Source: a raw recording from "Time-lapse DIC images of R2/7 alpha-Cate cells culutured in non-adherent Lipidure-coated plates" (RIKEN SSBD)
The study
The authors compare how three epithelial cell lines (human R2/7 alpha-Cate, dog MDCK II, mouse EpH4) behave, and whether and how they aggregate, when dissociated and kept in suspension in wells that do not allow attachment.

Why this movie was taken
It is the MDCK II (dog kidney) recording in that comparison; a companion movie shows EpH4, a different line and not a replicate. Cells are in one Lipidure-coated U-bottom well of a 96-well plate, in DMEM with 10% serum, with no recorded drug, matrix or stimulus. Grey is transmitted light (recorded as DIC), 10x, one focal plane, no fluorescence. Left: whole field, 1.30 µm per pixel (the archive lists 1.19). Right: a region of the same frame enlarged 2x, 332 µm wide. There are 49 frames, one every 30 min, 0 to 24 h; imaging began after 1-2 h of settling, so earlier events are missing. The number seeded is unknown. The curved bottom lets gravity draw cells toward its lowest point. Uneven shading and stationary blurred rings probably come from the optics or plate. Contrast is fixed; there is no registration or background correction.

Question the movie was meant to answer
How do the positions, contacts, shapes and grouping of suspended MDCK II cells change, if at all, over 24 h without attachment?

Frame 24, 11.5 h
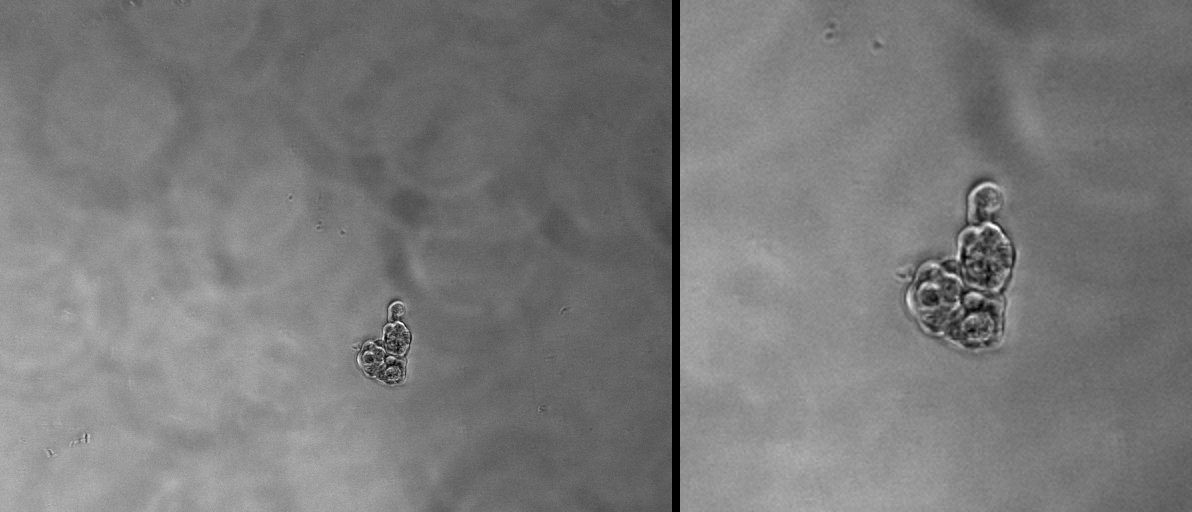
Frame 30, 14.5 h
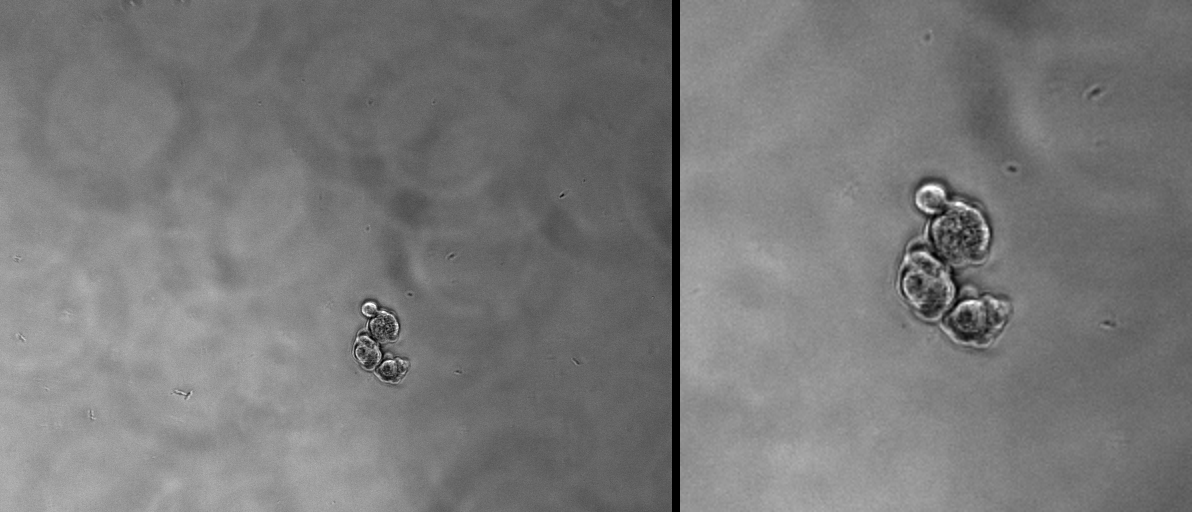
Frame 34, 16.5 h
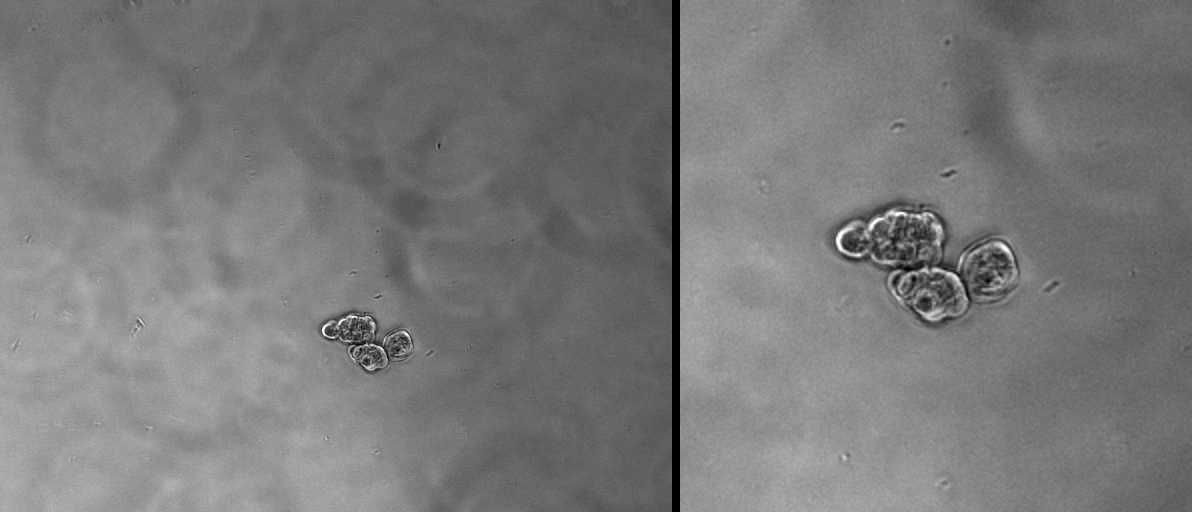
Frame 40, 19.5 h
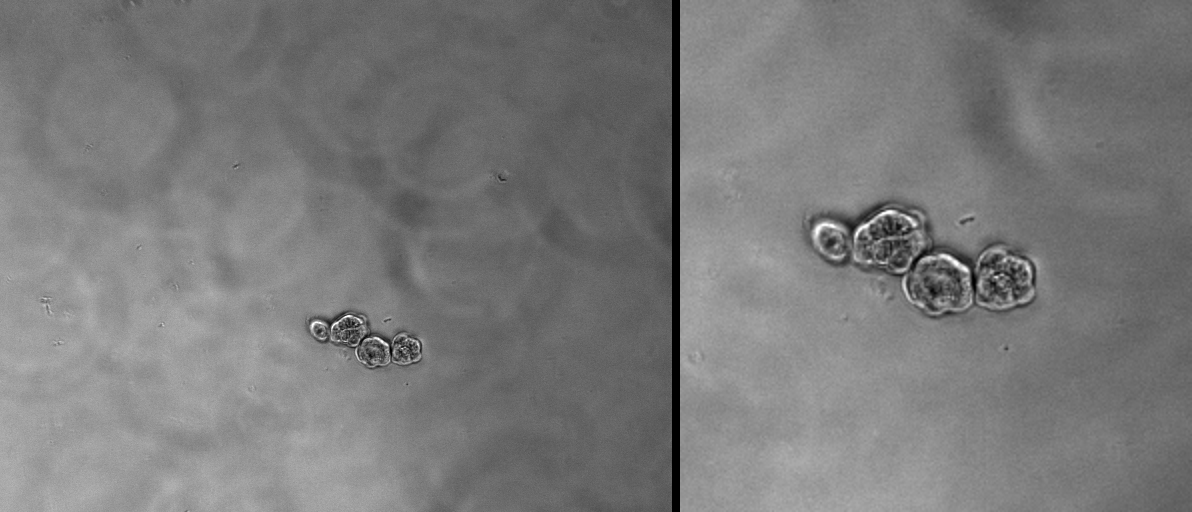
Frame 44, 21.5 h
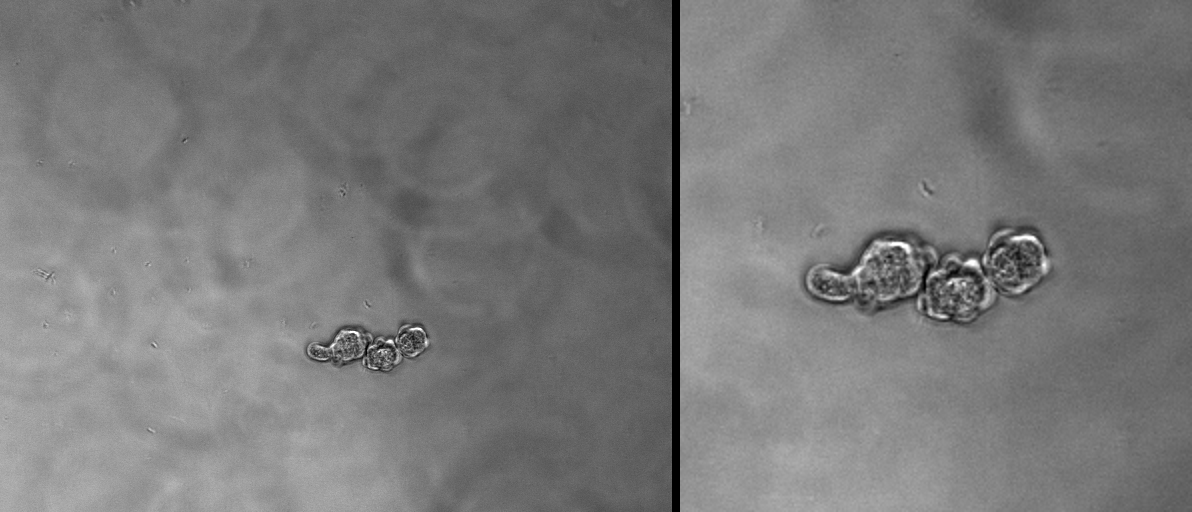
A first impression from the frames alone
Cohesive lobes stay in contact for about 12 h but never fuse, as if their surfaces had become mutually non-adhesive. Seen: three lobes pack tightly at 11.5-13.5 h and stay linked to 24 h. A sharp seam persists at both borders, and flat contacts (right-hand pair at 18.5-19.5 h and 23.0 h) shrink again. In the first 3.5 h, by contrast, single cells merged readily into smooth clumps, so adhesiveness seems to fall with clump age. Established: MDCK aggregates in suspension can carry apical proteins on their outer surface. Inference: early polarization could cap each lobe in apical, anti-adhesive membrane, leaving only small early junctions as links. High surface tension or jamming could give the same result. According to the notes, EpH4 in the same assay forms one mass.

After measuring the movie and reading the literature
Dog kidney cell clumps touch but stay separate
In one well where cells cannot attach, three clumps of dog kidney cells stayed linked like beads for about 12 hours without rounding into one mass, a failure to fuse that the authors had already reported for this cell line.

The finding mixes a published behaviour with a cause that this movie cannot test. Stains, paired young and old clumps, 3D imaging and replicate MDCK II wells would be needed, and none is available.

What is seen is one chain of three clumps in one well. The MDCK II cells compact within 2-4 h. From 11.5 h the three lobes, with a small terminal body, stay linked to 24 h and do not become one sphere. The outline lengthens from aspect ratio 1.39 at 13.5 h to 2.86 at 24 h as a triangle opens into a chain. Lobe centres show no net approach and the necks remain narrower than the lobes. EpH4, a different line, ends at aspect ratio 1.03, although solidity and circularity do not separate the two movies.

Several measurements go against the reading. Compared with 36 lines inside the lobes, the upper-middle seam is darker than all of them in 13 of 14 sampled frames, but the middle-right seam in only 8 of 14, and in none of the five from 22 to 24 h. The middle-right neck does not shrink away: after a dip of 1-2 um it widens from 32-33 to 37-39 um over the same period. That may be slow partial fusion, tilt or focus. Nor does age explain the behaviour simply: two large clumps meet with a border at 3-4 h and part at 4.5-5 h, by eye in one pair, while small cells still consolidate at 7-11 h.

The main result is in the source, PMC4231087, found by search and opened. Its text and captions say that MDCK II cells form several small spheroids at 4-6 h that do not fuse, whereas EpH4 and R2/7 alpha-Cate form a single one. I could not view the figure.

On cause, an apical anti-adhesive surface is possible but insufficient alone: all three lines are apical-outside in hanging drops, and two form one mass; R2/7 preformed spheroids fuse within hours unless alpha-catenin is hypersensitive. I lean to low junctional plasticity (inference, about 0.4), with slow fusion a live rival.

Enlargement and fixed contrast cannot produce the chain, and no frames are repeated, but a single focal plane could create or hide a seam. What remains beyond the paper is small: lasting linkage and an early border, in one well.

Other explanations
1) First reader's: apical, anti-adhesive outer surfaces. For: MDCK II hanging-drop spheroids are apical-outside at 1.5-2 days, with quite similar protein distributions in Lipidure plates. Against as a sufficient cause: EpH4 and R2/7 share that polarity yet form one mass, and R2/7 preformed spheroids fuse, with tight junctions remodelled at the interface. Could contribute if MDCK II polarize sooner. About 0.25.
2) Slow or small-force fusion not completed by 24 h, or poor cell health. For: late fading and widening at M-R, 5 of 5 sampled frames from 45 to 49. Against: U-M seam remains in 4 of those 5; EpH4 rounds within the movie. About 0.2.
3) Lobes continuous outside the focal plane, the seam being an optical edge. For: one focal plane. Against: lobes pivot from triangle to chain. About 0.1.
4) Surface matrix coat, as in ovarian blastuloid spheroids. Against: the source considers deposited matrix to lie inside the spheroids. About 0.05.

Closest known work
Nearest: PMC4231087 (opened; the source): same cell line, assay and non-fusion. Left over here: only the lasting chain linkage, the early (3-4 h) border in one pair and the late M-R change, each in one well.
PMC10511042 (opened in passages): R2/7 spheroids; wild type fuse, hypersensitive alpha-catenin mutant does not by 9 h; other cells, mutant cause.
PMC8358442 (opened in passages): ovarian cancer spheroids; early ones coalesce, mature ones do not, linked to a matrix coat; other cells.
PMC7387529 and PMC13405224: abstracts only; spheroid fusion beyond the liquid-drop model, and apical-out polarity.

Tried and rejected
Watershed contacts failed in several frames. Neck ratio at frames 7-10 invalid in crowded clumps. Shrinking flat contact: not supported. Persistent sharp M-R seam: fails after 22 h. Solidity and circularity: do not separate MDCK II from EpH4. Repeated frames: none; minimum consecutive-frame difference 4.57 (MDCK II) and 5.14 (EpH4) grey levels. EpH4 through-mass lines have a different brightness level and were not used as a seam control. Searches for a podocalyxin test of MDCK spheroid fusion found none.
Could processing create it? No projection or time averaging is recorded; the right panel is a 2x enlargement of one region with fixed contrast. These cannot create the triangle-to-chain change. A single focal plane could create or hide a seam, and half-hour sampling could miss identity swaps.

